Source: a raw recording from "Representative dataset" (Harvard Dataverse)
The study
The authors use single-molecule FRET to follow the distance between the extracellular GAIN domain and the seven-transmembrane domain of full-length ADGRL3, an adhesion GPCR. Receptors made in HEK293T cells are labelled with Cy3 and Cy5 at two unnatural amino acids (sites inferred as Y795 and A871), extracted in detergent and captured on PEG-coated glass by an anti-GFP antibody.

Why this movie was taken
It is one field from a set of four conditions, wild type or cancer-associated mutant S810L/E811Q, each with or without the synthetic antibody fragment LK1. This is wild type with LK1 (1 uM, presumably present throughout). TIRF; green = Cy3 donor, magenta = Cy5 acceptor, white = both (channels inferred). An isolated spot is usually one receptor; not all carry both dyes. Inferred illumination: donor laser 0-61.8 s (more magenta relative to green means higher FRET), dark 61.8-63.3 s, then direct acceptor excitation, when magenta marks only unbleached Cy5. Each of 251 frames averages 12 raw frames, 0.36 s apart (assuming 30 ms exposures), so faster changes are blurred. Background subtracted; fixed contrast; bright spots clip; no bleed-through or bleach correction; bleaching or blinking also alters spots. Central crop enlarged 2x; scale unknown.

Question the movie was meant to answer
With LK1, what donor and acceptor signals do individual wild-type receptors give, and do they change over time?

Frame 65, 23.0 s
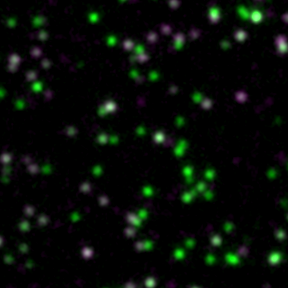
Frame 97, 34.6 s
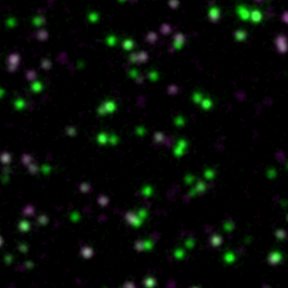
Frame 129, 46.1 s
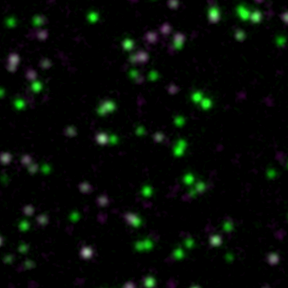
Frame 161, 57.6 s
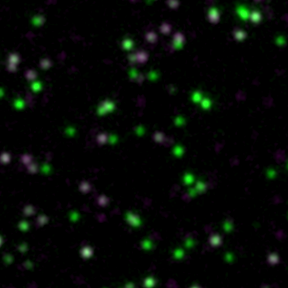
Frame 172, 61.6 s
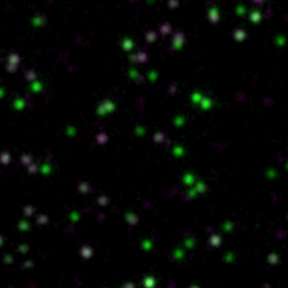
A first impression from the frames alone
A receptor stays Cy3-rich for about 49 s, visits high transfer once, and still has Cy5 nearby at the end. Seen: this receptor is dim and mixed to 11.5 s. It is brighter and Cy3-rich from 12.6 s to the end of donor excitation, except at 38.5 s, when it is clearly richer in Cy5 with less Cy3. Direct excitation at 63.4 s shows Cy5 at or very near its drift-adjusted position, though that Cy5 signal is elongated and may contain two dyes. Inference: the drop in Cy3 at 38.5 s suggests that this Cy3 belongs to the receptor and not to a Cy3-only neighbour. A live acceptor argues against bleaching. GAIN may sit far from the 7TM for tens of seconds and return briefly, adding a fourth candidate to the three in the notes. A mostly dark Cy5 that wakes briefly, or a nearby unrelated Cy5, remains possible.

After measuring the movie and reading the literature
Long low-transfer dwell with one brief close visit
One labelled receptor spent about 49 seconds with weak energy transfer between its two dyes, apart from one visit lasting no more than about a third of a second when transfer was strong; whether the protein itself moved is untested.

First, what could not be done: no raw 30 ms trace and no alternating excitation exist here, so live Cy5 during the dwell, and protein movement as the cause, remain inferences from one molecule.

The spot at the centre of the X-shaped group is dim until frame 35. At frame 36 Cy3 rises 3.6-fold while Cy5 rises slightly. It stays flat for 49 s except in frame 108, when Cy3 halves and Cy5 triples. Under red light a single-dye-level Cy5 lies on it, with another about 6 pixels below.

The excursion is real. Cy5 is 17 robust SD above its level, and the next largest deviation in 137 frames is 2.4. The weighted total is conserved (0.82 against 0.85 +/- 0.05), and the lost Cy3 and gained Cy5 share a centre to about 0.04 pixel. Neighbours are steady, so averaging, splicing or clipping did not create it. Averaging of 12 raw frames does hide its true height and length: E 0.54 is a mean and 0.36 s an upper bound.

Cy5 in the long state exceeds leakage: apparent E is about 0.12, and 51 of 54 spots without Cy5 have a lower Cy5/Cy3 ratio. This passes one of the reader's own refutation tests. Three measurements weaken it. Sensitised Cy5 is almost the same before (0.062) and after (0.071) the 12.6 s step, as a second Cy3 switching on would give. The long-state Cy5 centre sits up to 0.46 pixel towards the lower dye. Cy5 was low in the partial red-onset frame. A mixture of dyes or fast Cy5 blinking is therefore possible.

Entry at 12.6 s is not a fall in transfer, so the reader's account of how the state began fails. Cy3 brightening or a second Cy3 fits better; neither is established. In frame 108, though, more Cy3 was lost than the spot first had, so the later Cy3 must itself have transferred.

Similar low-transfer spots with live Cy5 occur in all four movies (21 spots). Brief visits occur in 2 of the 21, three in about 800 s: this one and a mutant without LK1. Injected visits were recovered at mean rates of 0.52-0.82 per movie and opposite-sign events numbered zero, so such visits are uncommon, but their absence from two movies means little. They are not shown to depend on LK1 or genotype.

The source could not be read. PMC12488864 reports from it three GAIN states with slow exchange, which covers long dwells with rare exchange. A fourth state is not supported. What may be left as new is the short visit alone.

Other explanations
1. Cy5 mostly dark, awake once (about 0.25). For: frame-176 deficit; 11 of 65 single-level spots have a dark frame under red light. Against: Cy5 above leakage for the dwell; only 1 of 54 live-Cy5 spots sits at leakage. Blinking much faster than 0.36 s with a small duty cycle is not excluded.
2. Second Cy3 or second receptor at the same spot (about 0.4 for the 12.6 s step; about 0.1 as the whole account of frame 108). For: item (b); 13% of glucagon receptors in a similar assay had two donors (PMC10514447). Against, for frame 108: Cy3 lost (0.34) is twice the original 0.174, so the later Cy3 must itself transfer.
3. Cy3 brightness change (about 0.5 for the 12.6 s step). Upward Cy3 steps: 22 of 93 spots here, 14/88, 26/96, 25/94 elsewhere; but only 12, 6, 8 and 3 have a leakage-only Cy5 change. Pure quenching would keep Cy5/Cy3 constant, whereas it falls about threefold, so this needs a simultaneous change in transfer.
4. Dye or linker reorientation (about 0.15 for the excursion): no polarisation data, untestable here.
5. Unrelated neighbouring Cy5 (below 0.05 for the excursion): Cy3 loss and coincident centres.
6. Averaging, clipping, drift or a spliced frame (below 0.02): neighbours steady, values below clipping, drift smooth.

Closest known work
Nearest relevant paper opened: PMC12488864 (passages), which summarises the source. Same: ADGRL3 GAIN states, few and slowly exchanging. Left as possibly new: a single visit of at most 0.36 s from a low state with Cy5 shown alive afterwards.
PMC11615224 (source; tried, not readable).
PMC13062082 (opened, passages): cites constrained GAIN movement; no traces.
PMC10514447 (opened, passages): glucagon receptor extracellular domain to 7TM smFRET; same is abrupt anticorrelated transitions and lower-FRET open states with agonist (0.67, 0.53); different receptor and E range; it also excluded traces with blinking over 5 s.
PMC5027553 (opened, passages): Cy3 brightens when a protein is close, on DNA; a lead for the 12.6 s step.
PMC12340805 (opened; no FRET text found).

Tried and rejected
- 12.6 s as a fall in FRET: rejected, Cy5 does not drop.
- Elongated Cy5 as one offset acceptor: rejected, two separable spots.
- Long-state Cy5 as leakage alone: disfavoured, 51 of 54 no-Cy5 spots have lower R/G. Three do not (0.8 here; 0.35 and 0.78 in mutant + LK1), and the looser leakage set also had outliers (up to 0.25 here); their cause was not traced.
- LK1 or wild-type specificity: not supported, the closest match is mutant without LK1.
- The looser excursion search also returned Cy5-down events, a multi-level spot here at (37,52), and a mutant + LK1 spot with no Cy5 left; not counted.
- One fixed leakage (0.048) and direct-excitation value (0.022) were applied to all movies; estimates were noisier in the mutants, so E there is approximate.

